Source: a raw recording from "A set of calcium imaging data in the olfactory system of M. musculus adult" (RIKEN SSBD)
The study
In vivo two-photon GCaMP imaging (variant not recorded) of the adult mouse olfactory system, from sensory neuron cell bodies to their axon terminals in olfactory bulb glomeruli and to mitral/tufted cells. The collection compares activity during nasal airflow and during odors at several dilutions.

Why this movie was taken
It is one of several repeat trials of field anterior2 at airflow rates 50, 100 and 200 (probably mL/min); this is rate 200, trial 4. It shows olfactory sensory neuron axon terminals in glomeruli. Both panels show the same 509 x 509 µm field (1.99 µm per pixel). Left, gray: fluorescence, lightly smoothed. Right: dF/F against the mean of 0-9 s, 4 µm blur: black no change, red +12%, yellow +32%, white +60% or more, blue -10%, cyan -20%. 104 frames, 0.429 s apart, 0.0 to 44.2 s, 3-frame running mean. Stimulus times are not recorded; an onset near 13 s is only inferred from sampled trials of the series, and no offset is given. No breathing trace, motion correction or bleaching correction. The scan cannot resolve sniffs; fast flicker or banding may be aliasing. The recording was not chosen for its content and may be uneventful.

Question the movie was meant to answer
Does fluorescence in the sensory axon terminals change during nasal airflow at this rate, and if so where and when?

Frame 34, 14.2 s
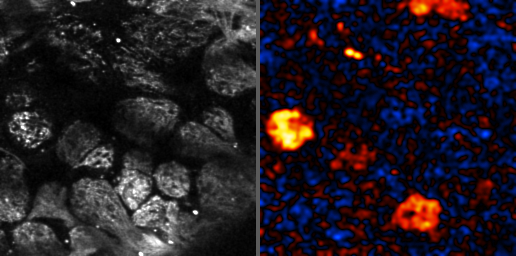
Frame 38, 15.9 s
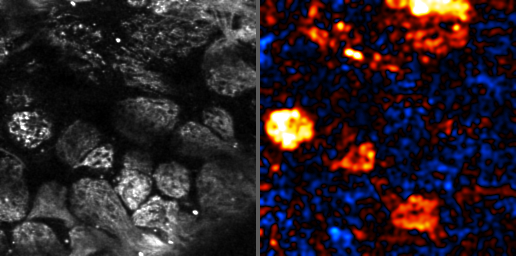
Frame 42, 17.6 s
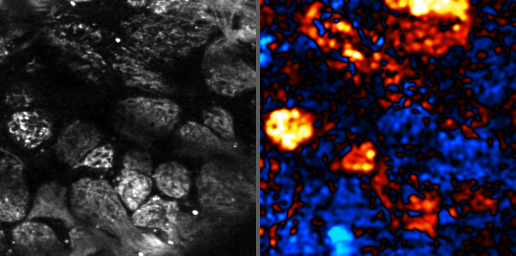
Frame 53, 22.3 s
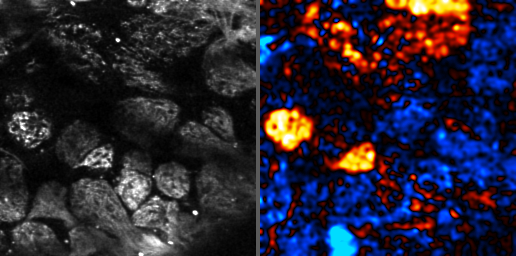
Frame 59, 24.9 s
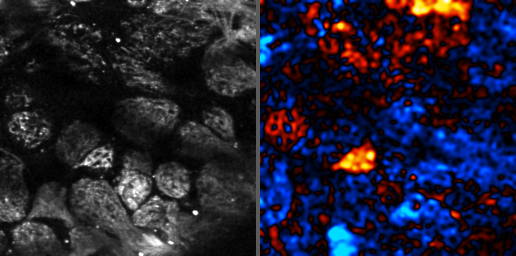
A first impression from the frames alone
One receptor channel ramps for about 9-10 s, then holds a plateau for over 10 s after the others clear, and ends with its own late fall. Seen: weak at 14.2 s, growing to a maximum near 23.6 s, partly falling by 26.2 s, then a plateau across the outline with a small rebound near 30 s, still clear at 37.8 s and nearly gone by 40.8 s. The isolated glomerulus was near baseline by 26 s. Inference: a plateau followed by a fall over 2-3 s is not one passive GCaMP decay. Continued firing from a lingering ligand, slow receptor shut-off or recruitment of less sensitive cells would fit. The notes report weaker tails and an early peak in one repeat, so the state may vary.

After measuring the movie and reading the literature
One glomerulus fades slowly after airflow, once
In one of six recordings, a single spot where smell nerve fibres end brightened slowly and took more than 15 seconds to fade while all nine comparison spots were much closer to rest, but it faded gradually rather than holding steady, and the other recordings only partly repeated this.

Each olfactory glomerulus collects axons of sensory neurons that express one receptor, so a glomerulus that stays bright while its neighbours go dark suggests that one receptor channel is still being driven. The first reader reported this for one small glomerulus. What drives it cannot be tested here: there is no odour-free control, no stimulus or breathing trace and no block of firing.

The core is real in this movie. The signal climbs to +0.44 at 23.2 s and is still +0.13 at 34-36 s. Field-subtracted at 26-38 s it is 0.235; the other nine sampled glomeruli reach at most 0.070, and none of 404 displaced outlines matches it. Drift is at most 0.3 pixel, and the rest of the field dims, the opposite direction. Smoothing and the running mean cannot make a tail this long.

The shape was over-read. The tail slopes down throughout 26-38 s, the best late fall takes about 13 s rather than 2-3 s, and the 30 s rebound is shared with the isolated glomerulus, the neighbour and the field. A delayed-fall model beats one exponential only after field subtraction; on the raw trace it does not (p=0.075), so the first reader's own refutation test is partly met.

The repeats count against a stable property. The tail exceeds that of the isolated glomerulus in 2 of 6 movies and stands alone in 1 of 6; in 200_1 the top-right glomerulus has an equal tail, in 200_2 and 200_3 the difference is within noise, and in 100_2 and 50_3 the isolated glomerulus is higher. At rate 100 the target shows no clear response.

Is it only slow dye or calcium clearance? In this trial two others fall with tau 0.75 and 1.8 s, and the same glomerulus fell with tau 2.5-3.7 s at rate 50 against 5.8-21.5 s at rate 200. That makes continued, declining input more likely (about 65%), but the rate-50 response was smaller and briefer, and one exponential suffices in several trials, so slow clearance stays open. Slow washout of a faint odorant is the leading specific cause (about 35%); activity unrelated to the stimulus is a serious rival, since another glomerulus rises alone after about 30 s in two movies.

The likely source paper (Iwata et al. 2017, inferred) could not be read. The nearest opened paper, PMC6768483, describes post-stimulus responses in selected lateral glomeruli caused by pressure change, not a slow tail. What remains is one variable example of slow after-activity, of low to moderate interest.

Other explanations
1) Spontaneous or ambient-odour activity not tied to stimulus end, about 20% (part of the 65%). For: a separate target bump at 28-32 s in 50_3, and large late rises of the upper-right glomerulus in 100_2 and 50_3 (0.174 and 0.354 at 26-38 s). Against: in 200_4 and 200_1 the tail is continuous with the evoked response. 
2) Slow transduction shut-off or slow calcium clearance in this receptor type, about 20%. For: single-exponential tails in 4 of 4 rate-200 trials. Against: faster fall in 50_3, not matched for response size. 
3) Residual airflow- or breathing-locked drive, about 10% (part of the 65%). For: shared 30 s bump. Against: strongest responders clear first. 
4) Focus, motion or baseline artefact as whole cause, about 3%. Against: ring, neighbour and displaced ROIs go down while the target is up, and the tail survives four reference choices. Baseline shift does shape the apparent break near 38-40 s. 
5) Recruitment of less sensitive cells: not testable here. The rest, about 12%, is undetermined.

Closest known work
Nearest opened: PMC6768483 (passages): OSN GCaMP6f in mouse; a subset of lateral-bulb glomeruli responds after odour removal, traced to a pressure change. Same: glomerulus-selective OSN activity after the stimulus. Differs: an off-response to vacuum in the lateral bulb, not a slow tail continuous with an airflow response. Left as new: only the slow tail in one glomerulus, in 1 of 6 movies clearly alone. 
PMC13116878 (opened passages): cites airflow-driven OSN responses in about 50% of glomeruli with amplitudes that vary by glomerulus; no single-trial tail in the passages read. 
PMC7073388 (opened passages): rise and decay times of paired odour-driven glomeruli, neither prolonged relative to the other. 
PMC4585128 (opened passages): 30 s odour habituation of peripheral input; no after-response in passages read. PMC9352350 (opened passages): no prolonged tail in passages read. PMC3578271 (opened): no match to the terms. PMC5960692 (not opened, abstract only): odour-specific post-stimulus calcium in Drosophila ORN axons.

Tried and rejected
Flat plateau and sharp late fall: rejected. Own 30 s rebound: mostly shared. Focus, motion or baseline as whole cause: rejected. Consistent selective tail across trials: rejected, 2 of 6 above the isolated glomerulus and 1 of 6 alone. Passive indicator decay: not excluded, only made less likely. 
Processing: frames are 8-bit display images with gamma, light smoothing and a 3-frame running mean (about 1.3 s), which blurs fast edges but cannot make a tail longer than 10 s; undisplayed detector offset scales dF/F but not its time course; the 0-9 s reference plus uncorrected baseline drift can create or hide the late break. Single focal plane, so out-of-plane light from a neighbour is not excluded, though the adjacent glomerulus shows no tail (-0.005). 
Not run: movies 100_3 and 50_4 (limit of five). Stimulus end is inferred from the fall of other glomeruli, 22.3-24.9 s by the isolated one at rate 200.

